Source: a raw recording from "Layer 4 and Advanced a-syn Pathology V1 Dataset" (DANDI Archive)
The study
Alpha-synuclein preformed fibrils, which seed Lewy-like aggregates, were injected into mouse primary visual cortex (V1). Neuronal calcium was then imaged in vivo to follow activity in layer 4 (Scnn1a-Cre:GCaMP8s mice, 3-6 months later) and at an advanced stage of pathology (Thy1-jRGECO1a mice, 11-13 months later).

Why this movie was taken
It is one of many runs in the collection, not chosen for what it shows, and may be uneventful. It is a spontaneous activity run in V1 of live Thy1-jRGECO1a mouse 1160, 11 months after injection; the file does not say whether it got fibrils or was a control. Two-photon imaging shows jRGECO1a, a red calcium indicator in excitatory neurons, which brightens when they fire and does not label aggregates. Left: fluorescence, fixed contrast. Right: same field, dF/F above each pixel's 30th percentile in this clip, 0% (black) to +56% (white); fine speckle is noise, embossed edges are tissue motion. The clip is 150 frames, 0 to 59.6 s, 0.4 s apart, from raw frames 1718-2317 of 3000 (10 Hz). Four raw frames are averaged per frame, with rigid alignment and smoothing in time and space, so fast events are blurred. Scale and depth are not given; the picture may be rotated or mirrored.

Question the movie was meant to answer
Does neuronal calcium change during spontaneous activity in this field, and if so where, when, and singly or together?

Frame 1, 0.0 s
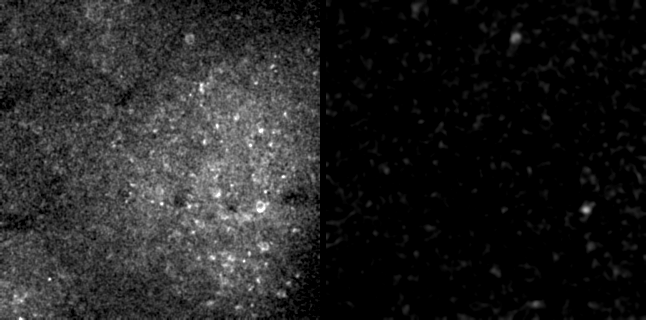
Excitatory neurons of primary visual cortex are being watched in a living mouse, in a network that stays active without a visual task because recurrent cortical connections, thalamic input and arousal keep driving it. When such a neuron spikes, voltage-gated channels admit calcium, which binds jRGECO1a and brightens the cell; pumps and buffers then clear the calcium over hundreds of milliseconds or longer, so each brightening is a smeared readout of recent firing. In other work, alpha-synuclein aggregates disturb synapses and excitability, but this animal's treatment is unstated and aggregates are not labelled, so the run can only show which cells are active, when, and whether together.

At the start most of the field is quiet. Two cell bodies, far apart, stand above their own baselines: a bright ring-shaped soma beside a dark, probably vascular gap, and a fainter ring at the field's upper edge. The rings fit cytosolic indicator excluded from the nucleus. Both are probably partway through calcium transients, though one frame cannot show whether they are rising or falling, or whether they share an input. The many small bright puncta show little matching dF/F, so they are probably neurites cut in cross-section or indicator trapped in lysosomes, as known for jRGECO1a, rather than active cells.

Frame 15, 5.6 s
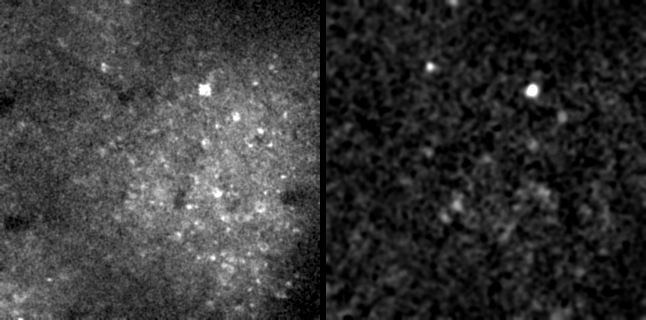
Neurons in this patch of cortex fire mostly in turn at first, then a wider recruitment begins. The two somata lit at the start stayed raised at 0.8 s and had largely faded by 2 s, which supports reading them as calcium transients. A central neuron then brightened by 2.0 s, held to 2.8 s and dimmed over the next two seconds, as expected when firing stops and calcium is cleared. The soma beside the dark gap rose again from 3.6 s, so it probably fired a second bout.

Now a neuron in the upper part of the field has jumped from near baseline within 0.8 s to the top of the dF/F scale, which suggests a burst of spikes rather than one. A distant cell rises almost as strongly with it, a neighbour more weakly. Neuropil signal also climbs from 5.2 s, to about 5% above baseline in both the dense and the sparse parts of the field, so a shared input is probably arriving. Steady puncta dim by about a tenth, so a slight focus shift accompanies the change and makes the weakest spots uncertain, but a shift that dims puncta does not easily explain a brighter neuropil.

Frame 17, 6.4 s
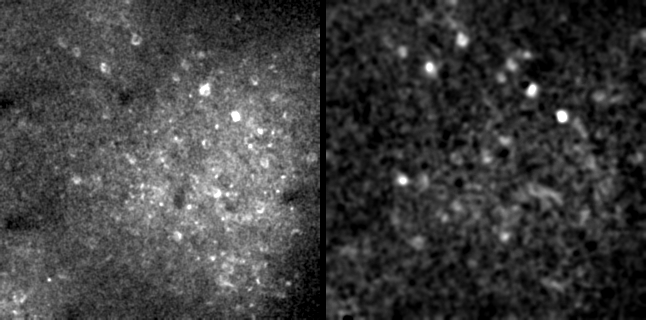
The network has moved from scattered firing to a loosely shared episode, so "mostly in turn" no longer describes this stretch. The weakly lit neighbour of the upper neuron reached the top of the dF/F scale by 6.0 s, as expected if it fired a burst, while the distant cell stayed active. A neuron on the far side of the field rose at 6.0 s and is brighter now, joined by a ring-shaped soma near the upper edge and a fainter cluster between them, so about 16 of the 60 most responsive cells are raised together. The first neuron has begun to fade.

Neuropil signal rises with them across the whole field, to about 8% above baseline, as expected when many axons and dendrites share a drive. The staggered onsets in separated places follow no clear travelling front. They probably reflect a common rise in excitability, from recurrent, thalamic or arousal-related input, with each cell reaching threshold at its own time. Slight tissue movement accompanies the episode: dark patches flank some cells and steady puncta are about a tenth dimmer. The weakest cells and the elongated, dendrite-like streaks are therefore uncertain, whereas the strong somata that built up over successive frames are convincing.

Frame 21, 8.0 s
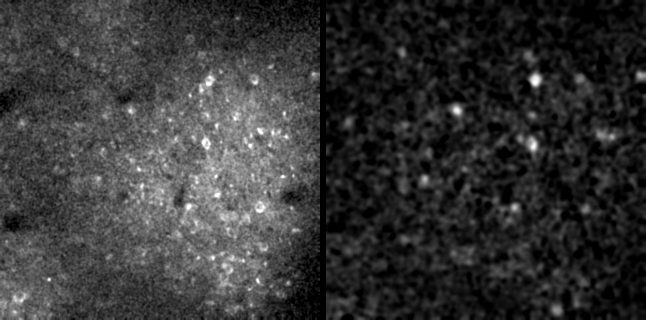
The shared episode is breaking up as the early cells quieten and others take over, so activity passes through a changing set of neurons instead of holding in one synchronous group. The first upper neuron loses most of its signal by 6.8 s, while its strongly lit neighbour holds until then and dims over the next 0.8 s, consistent with firing stopping and calcium being cleared. Meanwhile one cell of the faint upper cluster and a ring-shaped soma on the lower far side brighten at 6.8 s; the first fades by 7.6 s, the second a little later. In a closely spaced pair, one soma dims as its partner peaks, but this need not mean one drives the other.

Now a soma beside the first neuron, active since 7.6 s, stays bright, while a separate cell strengthens and a central ring lights up. Staggered recurrent excitation, with inhibition or spike-frequency adaptation ending each bout, would probably produce this. The streaks have gone, but neuropil signal is only partly down, from about 8% to 5% above baseline, so the common drive is waning rather than over. Steady puncta hardly change as the first neuron fades, so its loss is probably mostly real.

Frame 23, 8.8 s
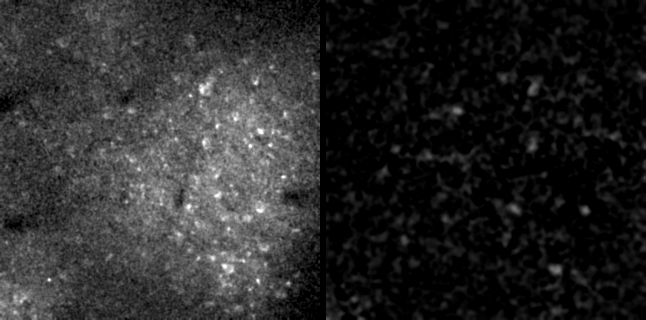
The shared episode ends within about a second, as the diffuse drive and the last active neurons decline nearly together. Neuropil signal goes first, from about 5% above baseline at 8.0 s to 1% at 8.4 s and slightly below baseline by 8.8 s. The upper soma, the separate cell and the central ring keep most of their signal at 8.4 s, then fall to less than half of it, or nearly so, by 8.8 s. A weaker cell to one side is lost earlier.

This loss is not too fast for calcium clearance: in visual cortex of Thy1-jRGECO1a mice the indicator halves in 0.11 to 0.18 s once a response ends (PMC6181368). The cells therefore probably stopped firing within a short time of one another, through loss of shared input or through inhibition. The tissue also shifts slightly, because some ring-shaped somata blur or fill in, but steady puncta lose only a few percent of their contrast, so movement is probably a minor part. The lower soma that now stands out may be firing, or may simply be cut at a brighter level, so it is not a secure new event.

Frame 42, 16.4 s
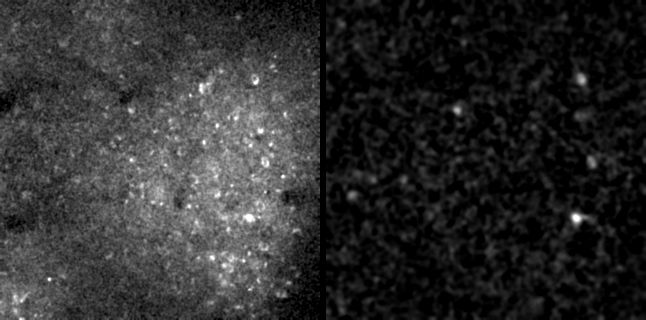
The network has returned to sparse firing, with different neurons taking separate turns and two weak field-wide rises among them. Few cells are active at 10.0 s even though ring-shaped somata are again distinct, which fits real quiet.

A soma near the upper edge brightens at 10.4 s, peaks at 12.0 s as neuropil signal rises about 4% with a few scattered cells, and is still modestly raised at 12.8 s. By then one member of the upper pair has reached the top of the dF/F scale, probably through a burst, while the neuropil has already fallen back. Most of its signal is gone by 14.0 s, as expected once calcium entry stops and pumps clear the load. By 15.2 s two distant somata are bright together over a second neuropil rise of about 4%, and both remain raised, more weakly, at 16.4 s as a lower cell peaks.

That lower cell and one of the distant pair were also raised at 11.2 s, so some neurons are recruited repeatedly. Shared input could explain the pairing, and the accompanying neuropil rise favours it, but one overlap is weak evidence. The streak beside the lower cell may be a dendrite or movement.

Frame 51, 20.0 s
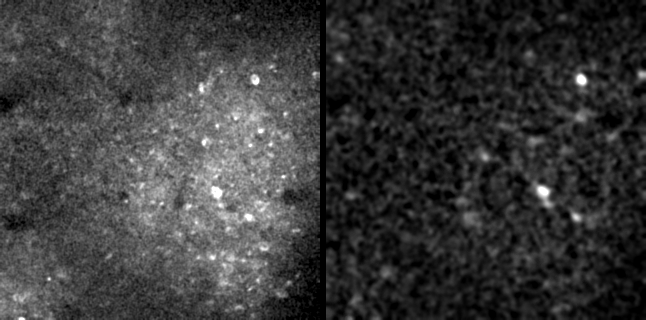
Neurons are still taking turns, but some are recruited again within seconds, and by 20.0 s several bouts overlap as diffuse activity rises. The lower cell holds its peak to 16.8 s, then loses about half of its signal by 17.6 s, as expected when firing slows and calcium is cleared. The two separated upper somata still raised at 16.4 s also fade, then brighten again by 18.4 s. One dims by 19.2 s, while the other reaches the top of the dF/F scale by 18.8 s and stays there. That plateau outlasts a brief burst and probably reflects continued spiking. Their repeated overlap modestly strengthens the case for shared input, but their different durations suggest that each cell's own drive or adaptation ends its bout.

A central soma, faint at 19.2 s, reaches the top of the scale by 20.0 s, probably through a burst, and the lower cell is brightening again. The central soma's short extension could be a proximal dendrite or a neighbouring cell. Neuropil signal has climbed to about 6 to 7% above baseline across the field, probably as many neurites share an input. Puncta dim by a few percent at the same time, so a slight focus shift makes the weaker spots uncertain.

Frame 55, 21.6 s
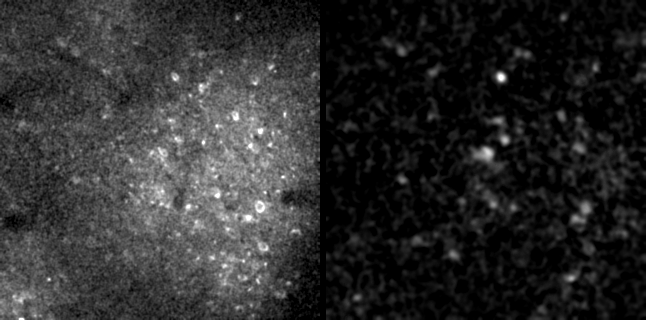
The network goes through a second shared episode and hands its strongest firing from one set of neurons to another. Neuropil signal peaks at 20.4 to 20.8 s, about 9% above baseline and as strong as in the episode near 6.4 s, with about 13 of the 60 most responsive cells raised at 20.8 s; it drops to about 2% by 21.6 s. A common input or arousal change would probably produce this.

The plateau cell in the upper field fades by 20.8 s, just as a separate upper soma jumps to the top of the dF/F scale and stays there through 21.6 s, probably firing a sustained bout. The central soma holds until 20.8 s, loses about half of its signal by 21.2 s and nearly all by 21.6 s, which calcium clearance alone allows. Its extension brightens slightly later and falls with it, which fits a proximal dendrite but does not exclude a co-active neighbour. Ring-shaped somata become clearer over the same period, notably one beside the dark gap, and puncta regain contrast after dimming by about a tenth, so a small focus shift may exaggerate weak gains, including the cluster left of centre. That cluster's gradual build-up favours some real activity.

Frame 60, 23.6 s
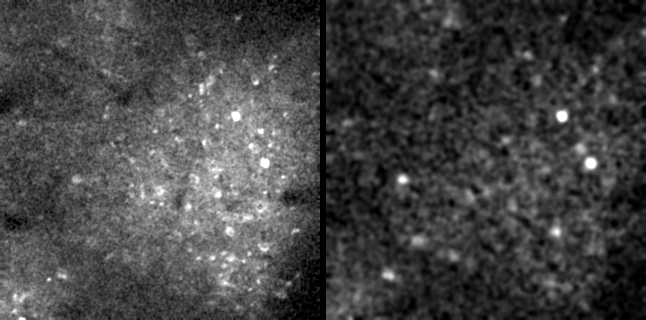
Strong firing passes to a new set of neurons while diffuse activity builds behind them. The upper soma active at 21.6 s fades over about 1.5 s, more slowly than jRGECO1a clears after firing stops in these mice, so its spiking probably tapers off. Two adjacent somata rise by 22.0 s: one reaches the top of the dF/F scale at 22.4 s and stays there, probably through continued spiking, while its partner declines from then on. Their different time courses suggest separate cells with some shared drive, though signal spill between them is possible. A third soma above them, modest until 22.8 s, reaches the top by 23.2 s as a distant cell brightens, and a lower soma joins at 23.6 s.

Neuropil signal climbs from 22.8 s across the whole field, from about 3% to 10% above baseline by 23.6 s, probably from many weakly active axons and dendrites sharing an input or arousal change. Slight movement accompanies it: puncta dim by a few percent and the ring-shaped soma beside the dark gap, active at 22.0 to 22.4 s, loses its outline by 23.6 s, so its final dimming may not be purely calcium clearance.

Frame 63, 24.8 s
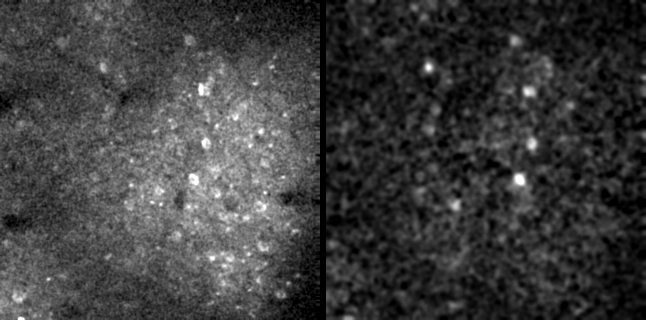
The network reaches its strongest shared activity so far, and individual neurons trade places within it. At 24.0 s neuropil signal is about 13% above baseline in the dense part of the field and 12% in the sparse part, and about 17 of the 60 most responsive cells are raised together. This far exceeds independent turn-taking and probably reflects a brief, widespread input or arousal change. It is waning rather than gone at 24.8 s, when neuropil is still about 8% up.

The plateau soma weakens from 24.0 s as a central soma and two small spots in the upper cluster brighten. The central soma is at its height at 24.0 to 24.4 s and dims, while one below it reaches the top of the dF/F scale by 24.4 s and holds at 24.8 s. A distant upper soma also brightens then. Overlapping bouts with separate onsets fit shared drive plus each cell's own adaptation, but do not show that one cell excites the next. The third soma fades over about 0.8 s, as calcium clearance would allow. Puncta dim by about a tenth, so slight depth movement accompanies the episode, but central somata stay in place, so sideways drift is unlikely.

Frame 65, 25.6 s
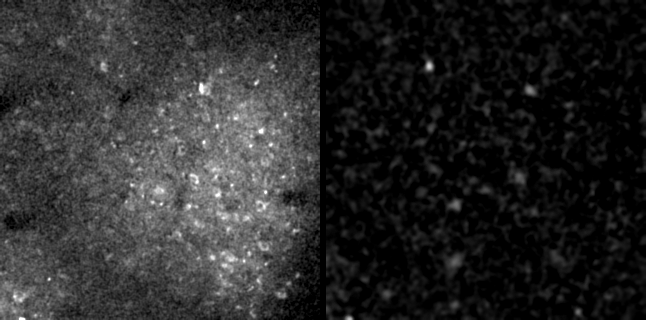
The network falls quiet after the shared episode, first cell by cell and then across the field. The central soma that peaked at 24.0 to 24.4 s is much weaker by 25.2 s, while the one below it fades later and the upper-cluster cell largely holds. These separate declines fit bouts ending through adaptation, inhibition or loss of shared input.

By 25.6 s nearly every remaining soma weakens and neuropil signal has fallen from about 8% above baseline at 24.8 s to baseline. The soma below the centre loses more than half of its signal in the last 0.4 s, which is within what jRGECO1a clearance permits (it halves in 0.11 to 0.18 s in V1 of these mice; PMC6181368), so firing there probably stopped. The focus also recovers: puncta that had dimmed by about a tenth regain their contrast and rings look sharper. That could change weak outlines but would not by itself darken the neuropil everywhere. The distant upper soma stays brightest throughout, having peaked by 25.2 s, so its bout probably outlasts the others. Quiet following a strong episode could reflect a behavioural or arousal change that also moves the brain, but behaviour is not shown.

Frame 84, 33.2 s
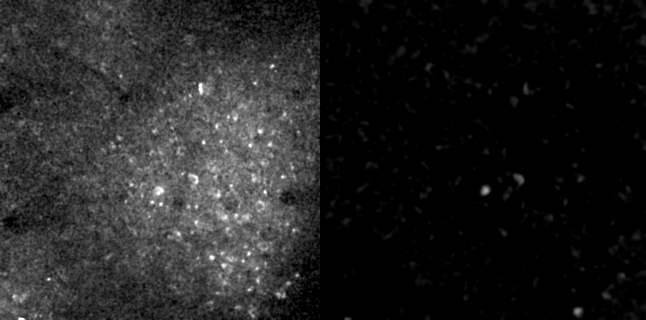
The network enters a long quiet, and most of the remaining firing comes from one central neuron in repeated bouts. From 26 s neuropil signal sits about 4 to 7% below its usual level, interrupted only by a small rise at 29.6 to 30.0 s. The central soma is modestly raised at 26.8 s, peaks at 27.2 to 27.6 s, falls by half by 28.4 s, then climbs to a second peak at 29.6 to 30.4 s. It is near baseline by 31.6 s and rises a third, weaker time around 32.8 s. Separate peaks suggest spike bouts with calcium cleared between them. With few active neighbours and little neuropil signal, its drive is probably its own or a small local input. A nearby soma rises by 27.6 s and persists as a weak crescent, which could be low-rate firing.

The soma beside the bright upper spots also brightens gradually, to its highest at 29.2 s, and is at baseline by 30.4 s, so a second neuron was probably firing slowly. Puncta keep their contrast throughout, which argues against a depth shift as the cause of these changes. Such isolated firing shows that single cells can stay active while shared drive is low.

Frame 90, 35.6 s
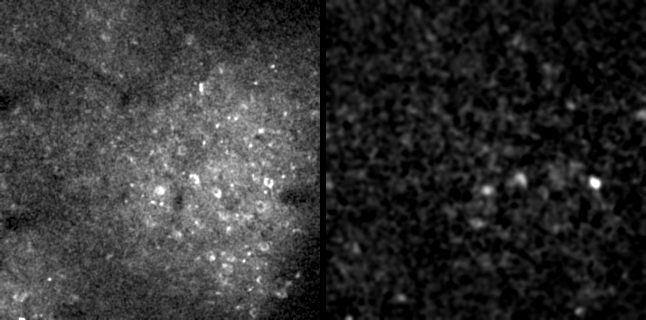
The network is becoming active again, as three neurons peak in sequence against a rising diffuse signal. The soma last seen as a weak crescent climbs from 34.0 s to the top of the dF/F scale by 34.8 s, then declines, so it probably fired a bout. The central soma is low at 34.0 to 34.4 s, peaks again at 35.2 s and is already lower, as another of its repeated bouts. A ring-shaped soma beside the dark gap appears at 34.8 s and strengthens through 35.6 s, probably through repeated spiking. It is a different neuron from the gap-side soma active at 0 and 22 s, which lies on the other side of a small gap of tissue and stays near baseline here.

Neuropil signal builds steadily across the field from 34.0 s, from about 4% below baseline to 4% above, while the soma at the lower edge changes little. Shared thalamic or arousal-related input, with cells recruited at different times, would probably explain this better than independent firing. The focus also shifts slightly: another central ring sharpens with little dF/F, and puncta dim by several percent. Movement could therefore contribute to the weak patches, but hardly explains the staggered peaks.

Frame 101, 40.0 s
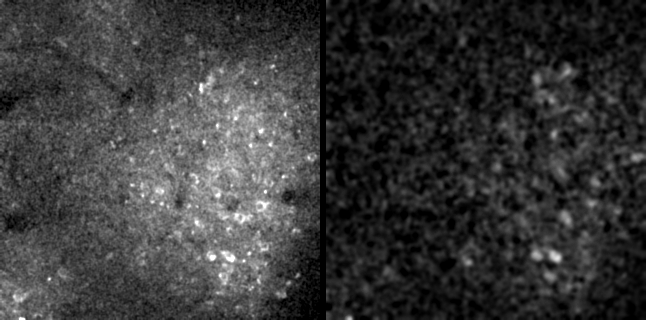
Strong firing narrows to two adjacent neurons while the network quietens, then a new shared rise begins. Neuropil signal falls by 36.4 s and is slightly below baseline from 37.6 to 38.4 s. The ring-shaped soma by the dark gap that lit up at 34.8 s stays near the top of the dF/F scale through 39.6 s, probably through sustained spiking. Its neighbour, faint at 36.4 s, reaches the top by 37.2 s, holds there to 38.0 s, then fades over about 1.2 s, so its firing probably tapers off. A thin process on its far side brightens and fades with it, probably a dendrite invaded by spikes. With so little neuropil signal, local or intrinsic drive seems likelier than a field-wide input.

Neuropil signal then climbs from 39.2 s to about 8% above baseline in the dense part of the field at 40.0 s, and 5% in the sparse part, as a pair of lower somata brightens. This probably marks real, widespread recruitment; the patchy upper cluster is less secure. The long-active soma meanwhile falls over about 0.8 s and its ring fades from view, as expected when firing stops and calcium is cleared, since puncta keep their contrast.

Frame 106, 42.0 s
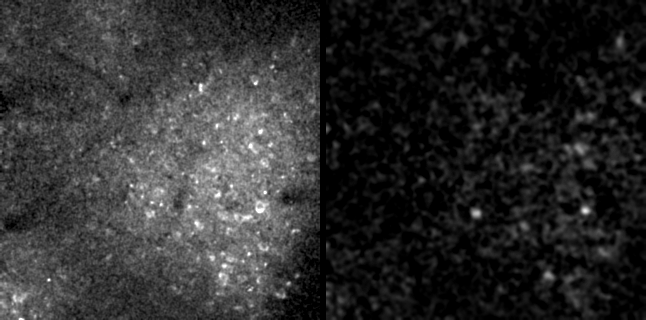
The network passes through another shared rise, in which a few neurons fire strongly, and then partly quietens. Neuropil signal that began before 40.0 s reaches about 9% above baseline in the dense part of the field at 40.4 to 40.8 s, as strong as at 6.4 s, and about 6% in the sparse part. It probably reflects a widespread input. Only about four or five of the 60 most responsive cells are clearly raised, so the rise is carried more by neurites than by somata in this plane. The lower pair fades meanwhile, one partner by 40.4 s and the other by 41.2 s.

An isolated upper soma, far from the densest cells, peaks at 40.8 s. A soma on the gap side of the field, building since 40.0 s, reaches the top of the dF/F scale by 40.8 s, probably through a burst. It holds to 41.2 s, is only slightly lower at 41.6 s and falls by 42.0 s, as expected from calcium clearance. Faint strands beside it could be dendrites carrying calcium, but are close to noise.

By 42.0 s neuropil signal is down to about 3%. The gap-side ring and a distant soma brighten; puncta keep their contrast, so both gains are probably real firing.

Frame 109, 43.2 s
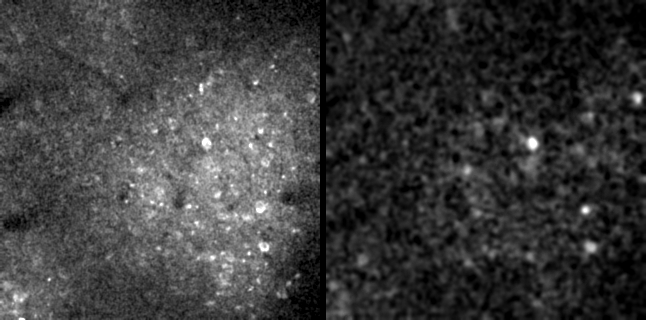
The network leaves its brief lull and is recruited cell by cell over a returning diffuse signal. The gap-side soma, a distant soma left of centre and one at the field's far edge strengthen by 42.4 s and stay bright at 42.8 s, so all three are probably firing. A soma above the middle of the field, near baseline at 42.0 s and still low at 42.4 s, is strong at 42.8 s and reaches the top of the dF/F scale by 43.2 s, probably through a burst or continued spiking. About nine of the 60 most responsive cells are raised at 42.8 s.

Neuropil signal rises from about 3% above baseline at 42.0 s to 7 to 8% at 43.2 s, in both the dense and the sparse parts of the field, close to the level of the episode near 6.4 s. A shared input would produce this. Within it, the left-of-centre soma loses nearly half of its signal by 43.2 s while a lower ring-shaped soma brightens. Such a loss within 0.4 s fits calcium clearance, and puncta keep their contrast, so this handover is probably real rather than a change of focus.

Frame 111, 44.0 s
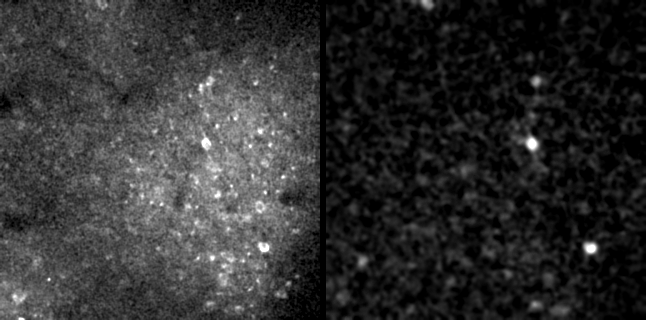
Strong firing narrows to two well-separated neurons as the shared episode ends around them. The upper-central soma stays at the top of the dF/F scale throughout, which favours continued spiking over a single burst. The lower ring-shaped soma climbs from moderate at 43.2 s to the top by 43.6 s and holds there, as expected of a real bout.

The gap-side soma is weak by 43.6 s and near baseline at 44.0 s, yet its ring remains visible and dimmer, as expected from calcium clearance in a cell still in the plane. The far-edge soma also fades, and neuropil signal falls from about 6 to 7% above baseline at 43.6 s to 2 to 3% at 44.0 s. The shared input has therefore probably passed its peak, and the two surviving bouts outlast it, perhaps sustained by local or intrinsic drive.

The small soma beside the bright upper spots rises modestly at 43.6 to 44.0 s, so it probably fires weakly too. The ring at the upper edge at 44.0 s is close to the border and less secure.

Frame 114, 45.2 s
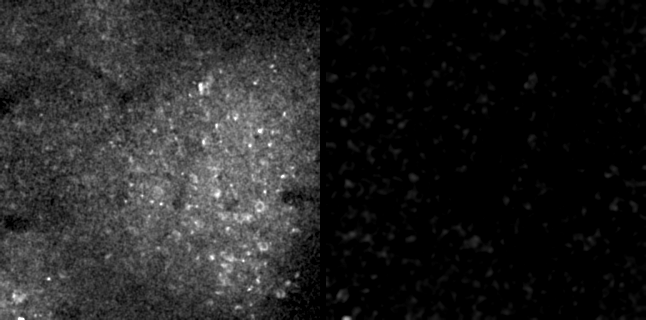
The network falls almost silent, with both surviving bouts ending within about a second and no neuron convincingly replacing them. The lower soma loses nearly half of its signal by 44.4 s and is low by 44.8 s; the upper-central soma falls a little later, through 44.4 and 44.8 s, to near baseline at 45.2 s. Both declines are spread over two or three frames and fit calcium clearance after spiking stops, with the lower cell simply stopping first.

Neuropil signal sinks progressively from about 2% above baseline at 44.0 s to 5% below it at 45.2 s in the densest part of the field, among the lowest levels in the clip so far. Axons and dendrites there are probably losing shared recurrent or thalamic drive, so local activity no longer sustains the two cells. Puncta keep their contrast and one ring-shaped soma persists, which argues against a general loss of focus, although a blood-volume change could also dim the neuropil. The small soma beside the bright upper spots fades with the rest. A bright spot at the lower edge is too close to the border to count as firing.

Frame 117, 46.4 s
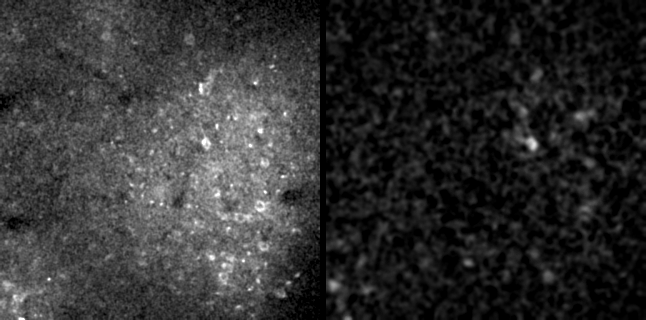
The network stays silent through 45.6 s, then begins to recover across the field with one cell in the lead. From 46.0 s the diffuse signal rises almost everywhere, from about 3 to 5% below baseline to 3 to 4% above by 46.4 s, while a soma above the middle of the field climbs from baseline to become the brightest cell, probably at the start of a firing bout. It is the same neuron that fired at 43 to 44 s. A soma farther toward the gap side and a few lower cells lift more weakly. A returning thalamic, recurrent or arousal-related drive could produce this, bringing the most excitable neuron to threshold first.

The leading soma changes from a small spot to a distinct ring as calcium fills its cytosol around the dark nucleus, and the soma beside the bright upper spots lifts too. Puncta keep their position and contrast, so a change of focus need not be invoked, although the weaker gains are not yet secure. The ring-shaped soma near the dark gap is clear with little dF/F, so being in focus is not the same as firing.

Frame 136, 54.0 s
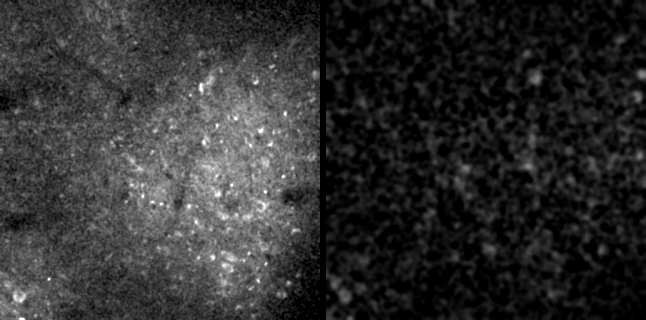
The recovering network completes one weak shared rise, returns to turn-taking, gathers into a second shared episode and quietens again. The leading soma reaches the top of the dF/F scale at 46.8 s and is still strong at 47.2 s, when a lower soma joins it over neuropil signal about 4% above baseline; it has lost about half by 47.6 s, as expected once firing stops.

By 48.8 s the upper soma that held a plateau near 19 to 20 s is near the top of the scale, with the gap-side soma only modestly raised. By 50.4 s a soma lying between them leads and stays bright at 50.8 s while the upper soma is weaker, and at 51.6 s the upper soma leads again over very low neuropil signal. These alternating bouts look like repeated recruitment with calcium clearing between turns, though they do not show mutual inhibition.

At 52.4 to 52.8 s the between soma is at the top of the scale, the gap-side soma is raised again, about ten of the 60 most responsive cells are active, and neuropil rises about 5% across the field, which favours a shared input. By 54.0 s the somata are nearly all near baseline, with neuropil still about 3% up. Calcium clearance can achieve this in 1.2 s, and puncta keep their contrast, so little of the loss need be movement.

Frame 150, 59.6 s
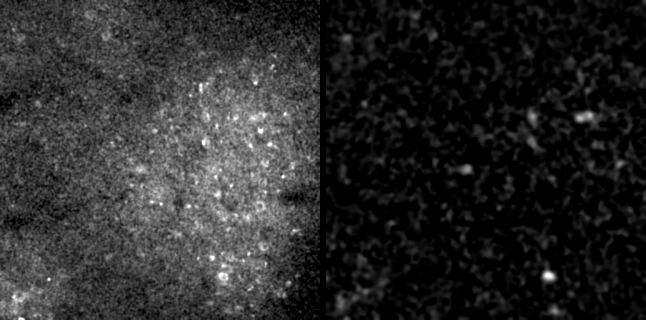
The network leaves the quiet with firing in a few separate neurons, so calcium again passes from cell to cell. By 54.8 s a soma left of the central gap and one in the lower cluster are near the top of the dF/F scale, probably bursting. The left soma stays at the top to 56.4 s, a plateau that suggests continued spiking, then weakens without quite going dark and brightens again modestly at 58.8 to 59.2 s. In the lower cluster the peak shifts to an adjacent soma by 56.0 s, and both are weak by 56.8 s, as calcium clearance would allow. Neuropil rises modestly, to about 5% above baseline in the dense part at 56.4 s, and another soma below the left one peaks at 57.2 to 57.6 s.

A third lower soma, already raised at 58.8 s, reaches the top at 59.2 s and holds at 59.6 s over very low neuropil, so it is probably firing a real bout. The new upper doublet is weaker; one of its members has been raised since 58.8 s, the other is less secure. Across the clip, neurons mostly fire in overlapping turns, with recurring episodes in which many rise together with the neuropil.

